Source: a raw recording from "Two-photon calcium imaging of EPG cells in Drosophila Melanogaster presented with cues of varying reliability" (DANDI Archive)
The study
The authors image EPG head-direction (compass) neurons in Drosophila walking on a ball with visual and/or wind cues, and ask how cue reliability shapes the head-direction signal and how cues are combined and learned.

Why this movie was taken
It is one of many recordings across flies and cue conditions, not chosen for its content. A head-fixed adult female (fly 66, 60D05/GCaMP7f) sees a bright stripe rotating in open loop, independent of its turns; stripe speed, direction and position are not in the file. GCaMP7f brightens with calcium, a proxy for activity. The protocerebral bridge runs across the frame; each half maps the full circle of directions. Top: fluorescence, mean of 12 planes. Bottom: rise above each pixel's 20th percentile in the clip, more smoothed; constant brightness is removed and leftover brain movement can appear. Clip 0 to 29.88 s, 138 frames (about 0.22 s each, two volumes averaged), rigid in-plane motion correction, fixed contrast, no bleaching correction. View rotated 90 degrees, possibly mirrored; scale unknown. Recorded cumulative heading: 0 at 0 s, -81 at 6 s, -24 at 7 s, -103 at 12 s, nearly constant to 16 s, -234 degrees at 27 s, the last value.

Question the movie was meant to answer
Where in the bridge is EPG activity over time, and does it change while the stripe rotates independently of the fly's turns?

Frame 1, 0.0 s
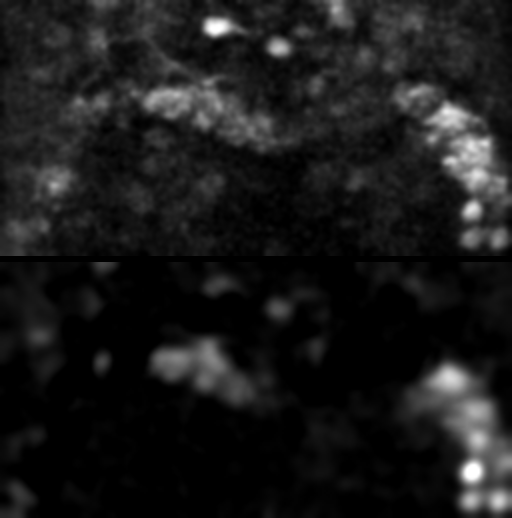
EPG neurons are the fly's compass cells. Each takes input in a wedge of the ellipsoid body and sends an axon to one glomerulus of the protocerebral bridge, so the ring of directions is laid out once along each half. From other work, local recurrent excitation and broad inhibition sustain a single bump of activity in the ring, seen as one bump per bridge half. Self-motion signals, via PEN neurons, rotate it as the fly turns (PMC5440168), while visual ring neurons tie it to landmarks through plastic inhibitory synapses. An open-loop stripe sets these inputs in conflict: the bump may follow the stripe, the fly's turning, or a compromise.

At the start the compass already holds a broad bump in each half. GCaMP7f is raised in the middle-to-inner glomeruli of one arm and in the middle-to-outer glomeruli of the other. The second patch looks stronger mainly because those glomeruli are brighter at rest; relative to baseline the two halves rise about equally. Their offset is shifted rather than mirrored about the midline, as expected from EPG wiring. Round bodies beyond the second arm's outer end are probably somata caught by the focus of the first volume, so they do not report EPG activity. One frame cannot say which cue set this position.

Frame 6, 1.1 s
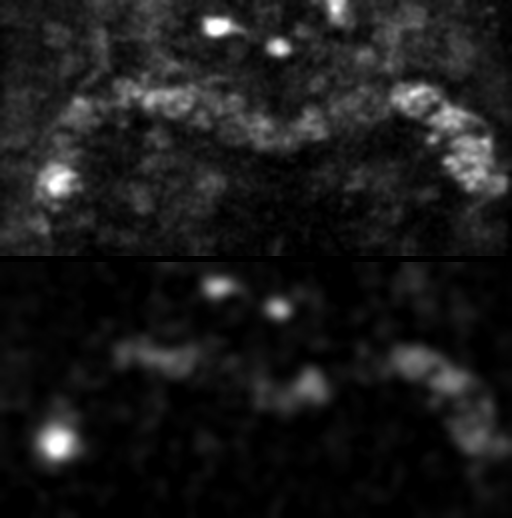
The EPG bump travels around the ring in the first second, then becomes split and broad. Between about 0.2 and 0.7 s, calcium shifts toward the midline in one arm and toward the outer end in the other. This is the same direction along the bridge, as expected when a single bump rotates. From 0.7 s the first arm's outermost glomerulus brightens, and by 1.1 s a patch lies at or just across the midline. These fit the bump wrapping from one end of each half's map to the other.

By 1.1 s, however, the strong patch in the second arm has faded and spread inward, and the first arm's middle glomeruli are weakly active again after dimming. Calcium summed over the bridge rises rather than falls, so the network has spread its activity, not lost drive. More than one direction is probably competing before inhibition selects a winner, although calcium decay and volume averaging could blend successive positions. Stripe drive and self-motion both remain possible.

The round bodies vanished within one frame, so they probably reflect a different focus in the first volume, not EPG activity.

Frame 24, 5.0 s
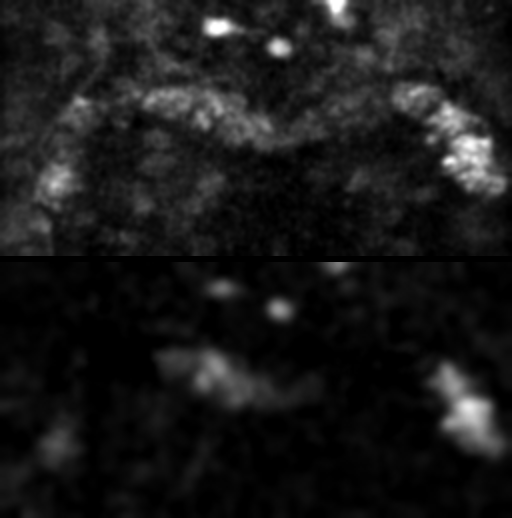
The EPG network settles on one direction, holds it, then rotates to another. At 1.7 s activity still has two peaks per half: the first arm's outer end with the second's innermost glomeruli, and the middle glomeruli of both. The matching pairs support real competition over calcium blur. By 2.4 s the middle pair is silent and the first pair remains through 3.1 s, as expected if broad inhibition lets one bump win.

From about 3.3 to 3.7 s a flank spreads toward the middle of both arms, then withdraws by 3.9 s. The bump instead crosses the seam, where each half's map ends meet. At 4.1 s the first arm's innermost and the second arm's outermost glomeruli light up while the old peaks are still strong and the middle glomeruli are dark. By 4.4 s both sides of the seam are equally active, and by 5.0 s the bump lies in the first arm's inner-to-middle and the second arm's outer glomeruli, close to the starting arrangement. Neighbours hand over in order, so one bump has rotated by about two glomeruli (nominally 90 degrees), opposite to its first movement. Without stripe position, the driving cue stays unknown.

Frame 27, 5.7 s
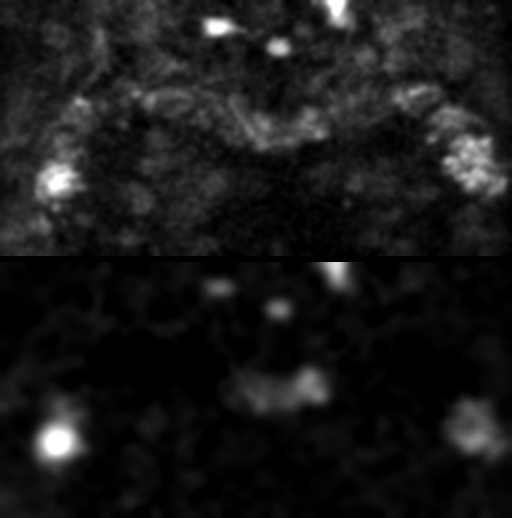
The EPG bump rotates again, in the same direction as in the first second. In the first arm calcium slides from the inner-to-middle glomeruli toward the midline, centring there by 5.5 s, and by 5.7 s the second arm's innermost glomeruli are active. The second arm's outer patch retreats outward and fades while the first arm's outermost glomerulus brightens steadily. This is one bump crossing the seam where each half's map ends meet. The fading patch is the new position's ring neighbour, so it probably reflects a bump straddling the seam, plus calcium decay, rather than a rival direction.

The bump is back near its 2.4–3.1 s position, having left it over the same seam at 3.9–4.6 s. The movement is therefore an out-and-back swing of the compass, not a full turn in one direction. Recorded heading falls steadily, by about 57 degrees from 3 to 6 s, so sustained turning cannot account for both halves of the swing. A stripe rotating steadily one way would not readily do so either, which leaves competing cues, brief unsampled turns or drift.

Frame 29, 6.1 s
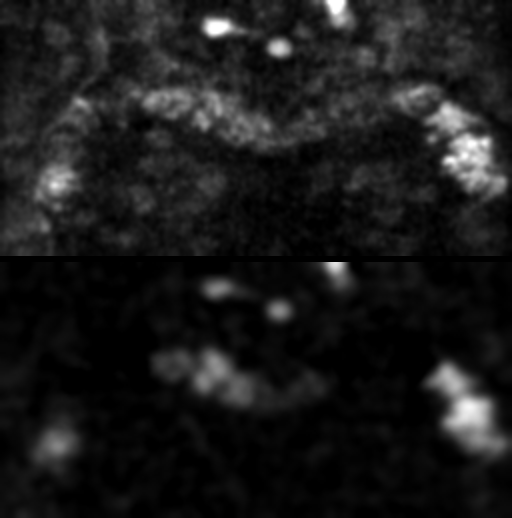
The EPG bump reverses, crossing back over the seam within about 0.4 s. At 5.9 s both sides of the seam are active: the first arm's outermost glomerulus and the second arm's innermost ones still hold calcium while their ring neighbours rise. By 6.1 s those old positions have dimmed. Activity has spread outward from the midline into the first arm's inner-to-middle glomeruli, and the second arm's outer patch has strengthened and extended inward. Both halves move the same way along the bridge, as one rotating bump should, and it regains roughly its 5.0 s position.

A steadily rotating stripe would not readily produce this reversal. Recorded heading changes by +57 degrees between 6 and 7 s, against its earlier net trend, so PEN-conveyed self-motion is a plausible driver, though the 1 s heading samples cannot fix when the turn began. The bump had crossed the seam in this same direction at 3.9–4.6 s, however, while recorded heading was falling. One matching turn is therefore weak evidence that turning drives these crossings.

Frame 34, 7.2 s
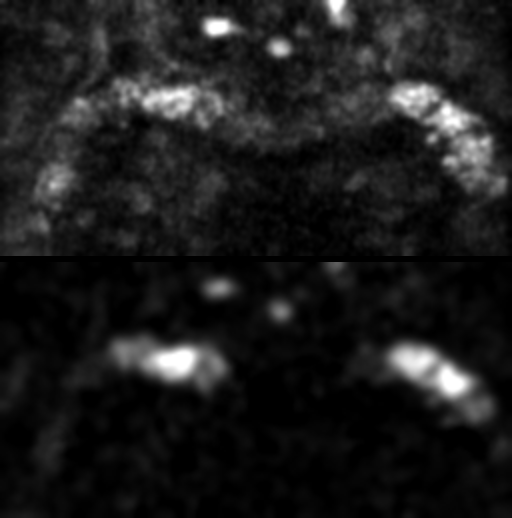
The EPG bump holds briefly after its reversal, then moves on in the same direction, away from the seam. From 6.3 to 6.8 s it stays in the first arm's inner-to-middle glomeruli and the second arm's middle-to-outer ones. At 6.8 s the second arm's peak tips outward and the first arm's outermost glomerulus faintly reappears. That may be a small step back toward the seam, but it is barely larger than frame-to-frame variation.

At 7.0 s calcium spreads inward in the second arm, and by 7.2 s both halves have shifted together by about one and a half to two glomeruli (nominally 70–90 degrees), most of it in a single 0.2 s step. The old flank fades as the new one rises, which suggests a fast continuous slide, with PEN or visual input exciting one edge while inhibition silences the other.

Relative to baseline both halves brighten, the first arm's peak more than the second's. In other work EPG bump amplitude rises with turning speed (PMC5440168, PMC9729112), so self-motion remains plausible. The recorded +57 degrees may have ended before this shift, however, so stripe drive cannot be excluded.

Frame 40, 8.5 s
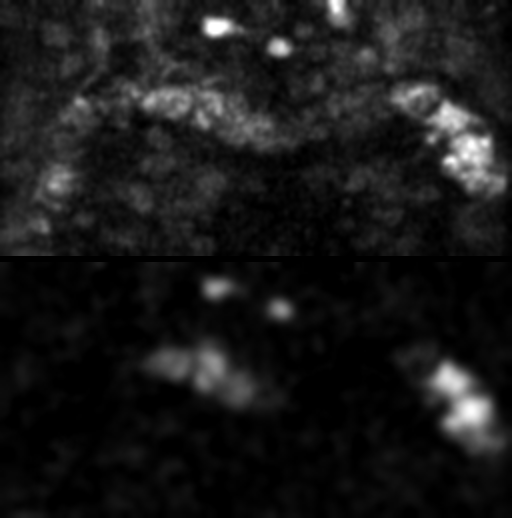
The EPG bump holds until about 7.6 s, then turns back toward the seam, undoing the slide seen at 7.0–7.2 s. In the second arm, activity passes outward between neighbours: the innermost active glomerulus fades from 7.9 s and is nearly silent by 8.3 s, while the third one out rises steadily to become the peak, with faint calcium starting beyond it. The first arm's activity spreads toward the midline in step, so this is one rotating bump, moving about one and a half to two glomeruli (nominally 70–85 degrees) in 0.9 s, more slowly than the 6.1 s reversal.

Recorded heading falls by 32 degrees between 8 and 9 s, so the bump's direction again matches the sign of the turn, as it did at 6.1 s. That favours PEN-driven self-motion, though a slowly moving stripe could contribute.

The bump also weakens in both halves, each ending near 0.9 times its resting fluorescence. The first arm looks much dimmer only because the glomeruli now active there are less bright at rest than their partners in the second arm.

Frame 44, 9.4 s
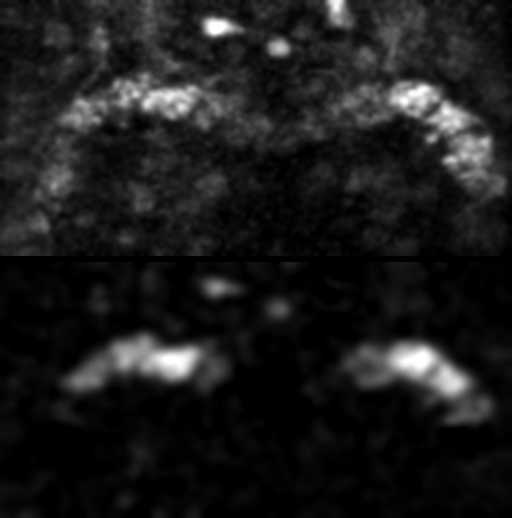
The EPG bump reverses again, sliding away from the seam into the middle of the map. It moves in two quick steps, by 8.9 s and by 9.4 s, with a pause between. In the second arm, each next-inner glomerulus rises while the outer ones fade, so the peak passes about two glomeruli inward (nominally 90 degrees). The first arm's activity moves outward in step, though its peak shifts only one glomerulus while a broad new flank rises. That lag may reflect calcium decay and averaging during a fast shift.

Relative to baseline both halves brighten, as at 7.2 s, and calcium summed over the bridge also rises, suggesting that amplitude varies with bump position or movement.

This direction opposes the recorded turning, which continues downward by 32 degrees from 8 to 9 s and 20 from 9 to 10 s, weakening the self-motion argument made at 8.5 s. A counter-turn shorter than the 1 s heading samples, or stripe drive, could explain it. The middle glomeruli light strongly when the bump passes them here, so their darkness at 4.1–4.4 s supports the seam route then.

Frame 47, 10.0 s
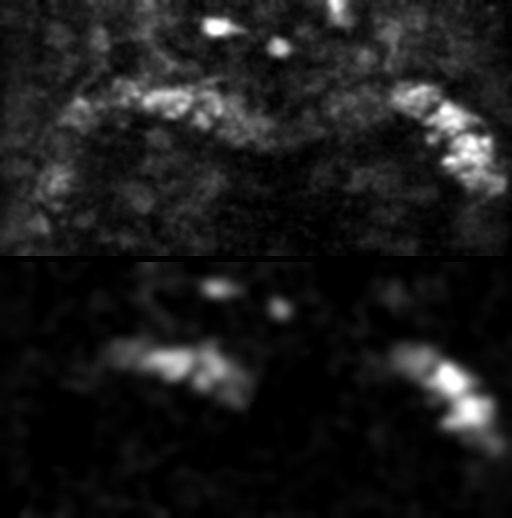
The EPG bump reverses once more and slides back toward the seam, undoing much of the previous shift. It barely moves by 9.6 s, then steps quickly by 9.8 s. In the second arm, the previous peak dims while its two outer neighbours take over, a shift of roughly one and a half to two glomeruli (nominally 70–90 degrees). The first arm's outer flank fades as activity spreads toward the midline, so both halves again report one rotation. By 10.0 s movement has stalled, and activity concentrates in two second-arm glomeruli.

This direction matches the heading fall of 20 degrees between 9 and 10 s, but repeated reversals within about 3 s are hard to explain by a steadily rotating stripe alone. Heading falls at every sample from 7 to 10 s, so alternating turns would have to be shorter than a second; competing cues or drift are at least as likely.

The first arm looks dim again near this position, as at 8.5 s, but relative to baseline the two halves match. The asymmetry therefore reflects resting brightness of the glomeruli, from uneven expression or sampling. The shared rise and fall of both halves is the activity to interpret.

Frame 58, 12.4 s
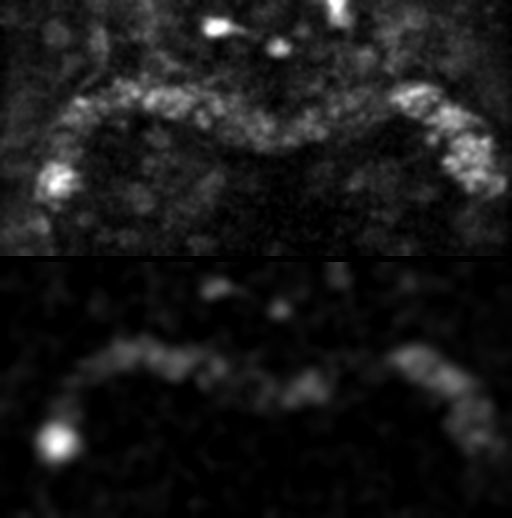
The EPG bump first creeps away from the seam, then returns and crosses it, leaving a weaker rival behind. By 10.9 s calcium has moved inward in the second arm and outward in the first by roughly one glomerulus, and both halves brighten relative to baseline. It then wavers, weakens and broadens. At 12.0 s activity lies toward the midline in the first arm and near the second arm's outer end, about two glomeruli back; by 12.4 s the first arm's outermost glomerulus dominates, with the second arm's innermost ones weakly active.

Meanwhile, the first arm's middle glomeruli and the second arm's inner-to-middle ones, dim at 12.0 s, rise again. Decay alone would not produce this rebound, so two directions are probably competing, as around 1.7 s, with inhibition not yet silencing the loser.

Recorded heading rises 19 degrees between 10 and 11 s and falls 43 between 11 and 12 s, so the creep and the return to 12.0 s both match the fly's turning, and PEN-conveyed self-motion is plausible. Heading is then nearly constant to 16 s, so the final crossing probably owes little to sustained turning. Stripe drive or internal drift becomes more plausible for that step.

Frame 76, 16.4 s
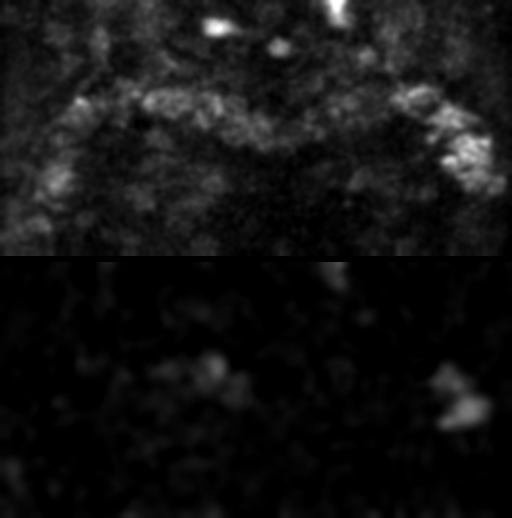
The EPG bump moves beyond the seam, settles there, then weakens and crosses back while recorded heading barely changes. The rival direction from 12.4 s briefly gains the upper hand: by 13.1 s calcium is strongest in the middle of both arms, while the first arm's outermost glomerulus dims but stays active. By 13.7 s that middle activity has fallen, and a broad bump holds until 15.0 s in the first arm's outer glomeruli and the second arm's inner ones.

Activity then drops sharply by 15.7 s, with faint calcium on both sides of the seam. By 16.4 s a weak bump occupies the first arm's inner glomeruli and two outer ones in the second, opposite to the direction tied to falling heading.

Sustained turning is thus an unlikely driver. Stripe drive, or drift of a weakly anchored ring, is more plausible. The abrupt drop argues against bleaching; reduced walking could contribute, but walking speed is not recorded here.

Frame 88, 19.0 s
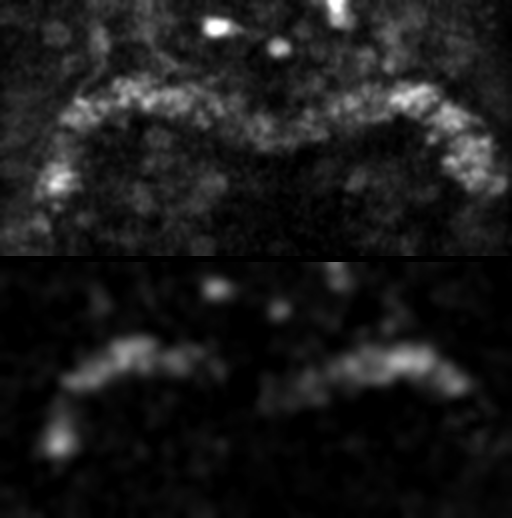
The EPG network rebuilds a strong bump on the near side of the seam, holds it, then abandons that direction abruptly. By 16.8 s calcium has risen in both arms, and by 17.2 s the bump has edged toward the seam, as the first arm's outermost glomerulus lights and the second arm's outer ones strengthen. It steps back, holding its highest and narrowest peak of this interval from 17.7 to 18.1 s, so the collapse around 15.7 s was a reversible weakening of the network.

At 18.5 s the bump's peak dims and it edges toward the seam again. At 18.8 s it flattens: weak calcium spreads through most of the bridge while the summed activity rises. By 19.0 s the second arm's outer glomeruli are almost silent, and activity spans the first arm's outermost-to-middle glomeruli and the second arm's inner-to-middle ones, about half the ring (nominally 180 degrees) away. The flat stage shows no preferred route, so neither a seam crossing nor a passage through the middle can be claimed. It fits the old bump losing its hold while another forms elsewhere, or a fast sweep blurred by calcium decay and volume averaging. Recorded heading falls by only 26 degrees between 18 and 19 s, too little for turning alone.

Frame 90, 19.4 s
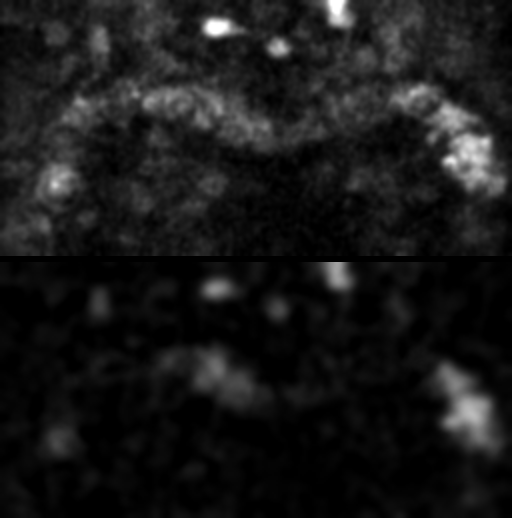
The EPG network gathers its activity back into one bump, almost where it was at 17.7–18.1 s, so the departure I described at 19.0 s was only a brief excursion. At 19.2 s calcium is weak and spread through most of the bridge: the first arm's outermost glomerulus and the second arm's inner and middle ones persist, while the second arm's outer ones are already rising. By 19.4 s those outer glomeruli dominate, with a matching patch in the first arm's middle-to-inner glomeruli. The rest is nearly silent, as expected once broad inhibition suppresses the losing directions.

The route is uncertain. If the bump swept on in one direction it completed a full turn in about 1 s, but recorded heading falls 26 degrees between 18 and 19 s and rises 26 by 20 s, so turning alone would not readily explain it. A jump out and back is equally possible, and the lingering seam activity permits a return over the seam. The diffuse states at 18.8 and 19.2 s more likely reflect brief destabilisation and re-formation, although calcium decay could mimic part of it.

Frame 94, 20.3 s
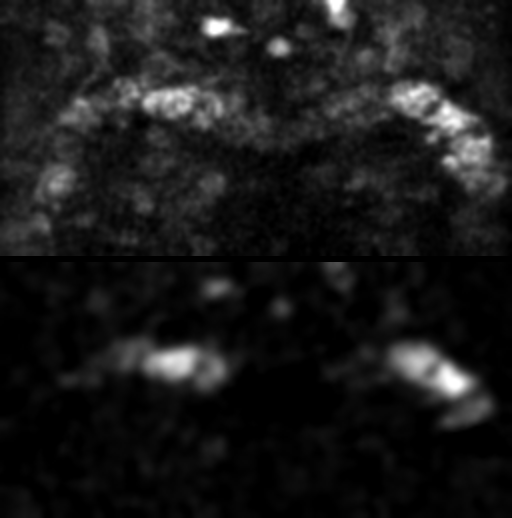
The EPG network strengthens its re-formed bump and slides it away from the seam, into the middle of the map. In the second arm, the next-inner glomerulus takes over as the peak by 19.8 s. Activity then stalls, and by 20.3 s a quick step recruits a further inner glomerulus while the outer one fades. The first arm's activity leaves its inner glomeruli and moves outward to the middle in step, so the bump has rotated by about two glomeruli (nominally 90 degrees), more than half of it in the last 0.2 s.

Recorded heading rises by 26 degrees between 19 and 20 s, a counter-turn within the longer fall, and its sign matches this direction. PEN-conveyed self-motion may therefore have contributed to the first part, although the shift is larger than the recorded turn and the quick step follows it, so stripe drive or drift is needed as well.

Both arms brighten as the first arm's outermost glomerulus, flickering until 20.1 s, falls silent. Recurrent excitation and inhibition have probably consolidated one direction.

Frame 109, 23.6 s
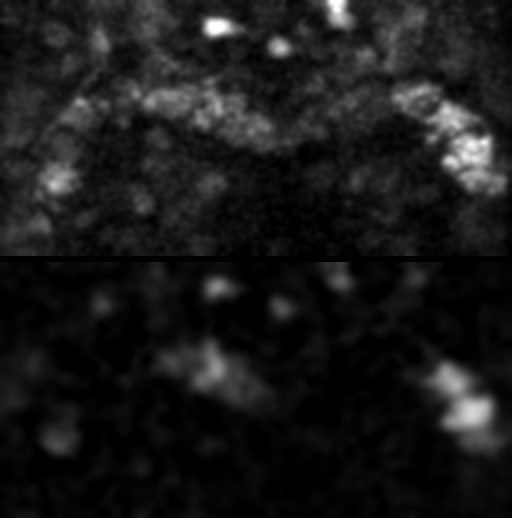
The EPG bump swings toward the seam, steps back, then spreads and leans toward the seam again. Between 20.5 and 20.9 s calcium passes outward in the second arm and toward the midline in the first, by roughly one and a half glomeruli (nominally 70 degrees), and it holds there until 21.4 s. By 21.8 s both halves have moved back by about one glomerulus. The return is no faster than the outward swing.

Recorded heading follows the same signs: it falls 18 degrees between 20 and 21 s, rises 16 between 21 and 22 s, and falls 32 between 22 and 23 s, when the bump leans toward the seam again. Small alternating turns carried by PEN neurons are therefore a plausible driver here, although the bump moves further than the recorded turns.

The bump peaks at the return, then loses nearly half its height by 22.5 s in nearly the same position. Calcium summed over the bridge does not fall, so the bump flattens and spreads rather than losing drive. At 22.7–22.9 s the first arm's outermost glomerulus flares with faint partners near the second arm's inner end, so the broad bump may reach across the seam or face a weak rival. By 23.6 s it narrows again.

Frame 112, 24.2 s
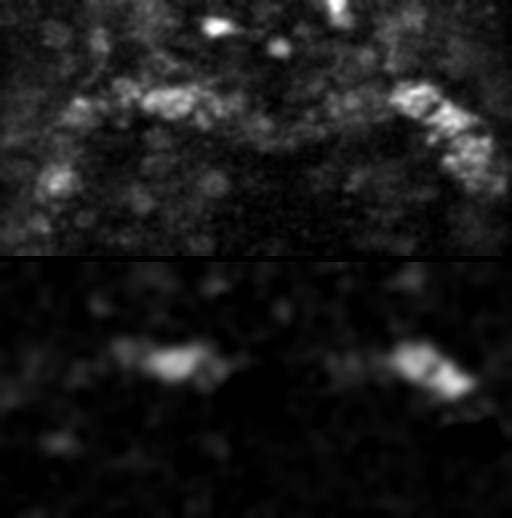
The EPG bump swings back from the seam again and continues into the middle of the map. Calcium passes between neighbours in the second arm. By 23.8 s the next-inner glomerulus has taken over as the peak, while a further inner one starts to rise. By 24.2 s those two share the activity and the old outer peak has dropped to about its baseline. The first arm's patch leaves the inner glomeruli and moves outward to the middle in step. The bump has therefore rotated about two glomeruli (nominally 90 degrees) in roughly 0.65 s.

This orderly handover fits a continuous rotation, with one edge excited and the trailing edge inhibited, better than a jump or competing directions. Its direction opposes the recorded turning, which falls by 7 degrees between 23 and 24 s and 42 by 25 s with no sampled counter-turn. Self-motion is therefore an unlikely driver of this step, and stripe drive or drift more plausible.

The first arm's patch narrows and looks brighter as it reaches glomeruli that are brighter at rest, but relative to baseline neither half strengthens. Its outermost glomerulus fades, again without a clear partner.

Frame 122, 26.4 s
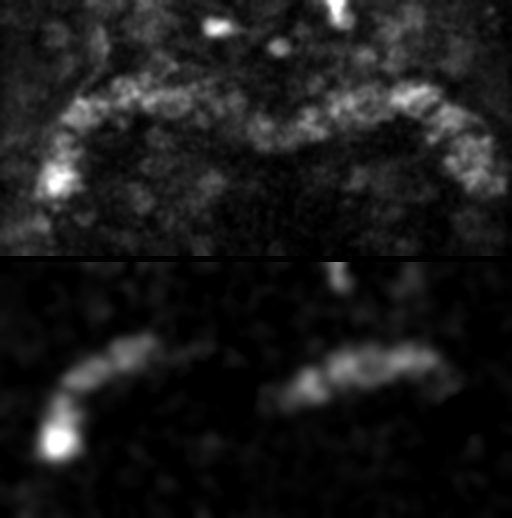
The EPG bump continues its slide away from the seam, then relocates across the ring twice. At 24.4–24.6 s calcium reaches further inward in the second arm and outward in the first, with both halves stronger. By 24.9 s the peak flattens as the first arm's outermost glomerulus and the glomeruli around the seam rise.

By 25.1 s activity is strongest in the first arm's innermost and the second arm's outermost glomeruli, nearly half the ring (nominally 145–180 degrees) from 24.6 s. The old position fades in place while the new one grows, so this looks more like a handover between two directions than a slide. The bump then drifts away from the seam by about one and a half glomeruli to 25.7 s, and flattens at 26.0 s. By 26.2 s it has crossed about half the ring again, and by 26.4 s the first arm's outermost glomerulus dominates a tail reaching its middle, the second arm is active from inner to middle, and the old peaks are silent.

Flattening before a half-ring relocation resembles 18.8–19.0 s, suggesting a flattened bump is easily displaced. Recorded heading falls by 42 degrees between 24 and 25 s and 13 by 26 s, too little for such moves. Routes remain open, and the matched shift in both arms argues for real activity over brain movement.

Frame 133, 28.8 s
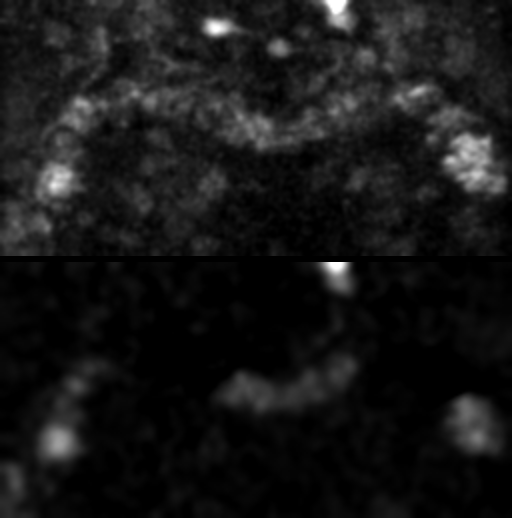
The EPG network narrows its broad bump, parks it beside the seam, then begins to cross. By 26.8 s calcium has faded in the middle of both arms, and by 27.3 s it is concentrated in the first arm's outermost glomerulus and the second arm's innermost ones, as expected if inhibition trims the trailing flank. The bump stays there until 28.4 s, apart from a small partial rebound of the middle flank at 27.9 s.

By 28.8 s those peaks dim as the second arm's outer glomeruli brighten strongly and midline activity spreads into the first arm's inner ones. Active glomeruli on both sides of the seam are ring neighbours, so one straddling bump is likelier than two rivals.

Both shifts oppose the direction tied to falling heading. They modestly strengthen the middle route at 26.0–26.4 s, which would make this nearly a full turn since then. Stripe drive is plausible, but heading is unrecorded after 27 s.

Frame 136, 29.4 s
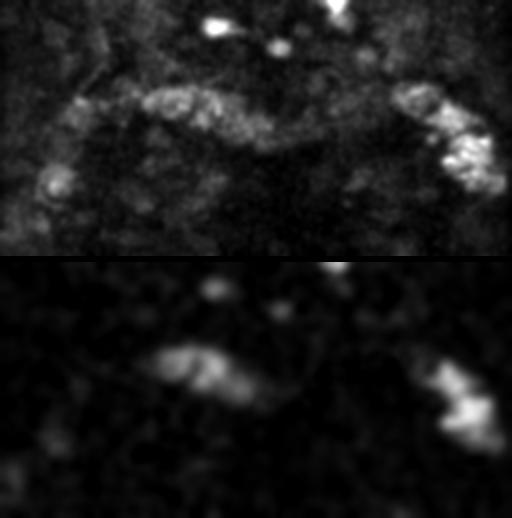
The EPG bump finishes crossing the seam, moves on and strengthens. At 29.0 s it still straddles: the second arm's outer glomeruli are rising while its innermost one and the first arm's outer glomeruli hold fading calcium. The quick step comes by 29.2 s, when those old positions fall nearly silent, a further inner glomerulus joins in the second arm, and the first arm's activity spreads from the midline to its middle. By 29.4 s the bump stays put while both halves brighten.

This neighbour-to-neighbour handover supports one rotating bump over rival directions. Recurrent excitation is probably amplifying the new position as broad inhibition clears the old, and the tail at 29.0 s could be calcium decay. Two cell bodies above the bridge brighten while a third dims. Across the clip so far the first two have been bright when the bump lay on this side of the seam and the third when it lay beyond it, so these are probably EPG somata reporting their own directions rather than focus drift.

The direction continues away from the seam, completing either nearly a full turn since 26.0 s or an out-and-back excursion. Without stripe position or heading, the driver stays unresolved.

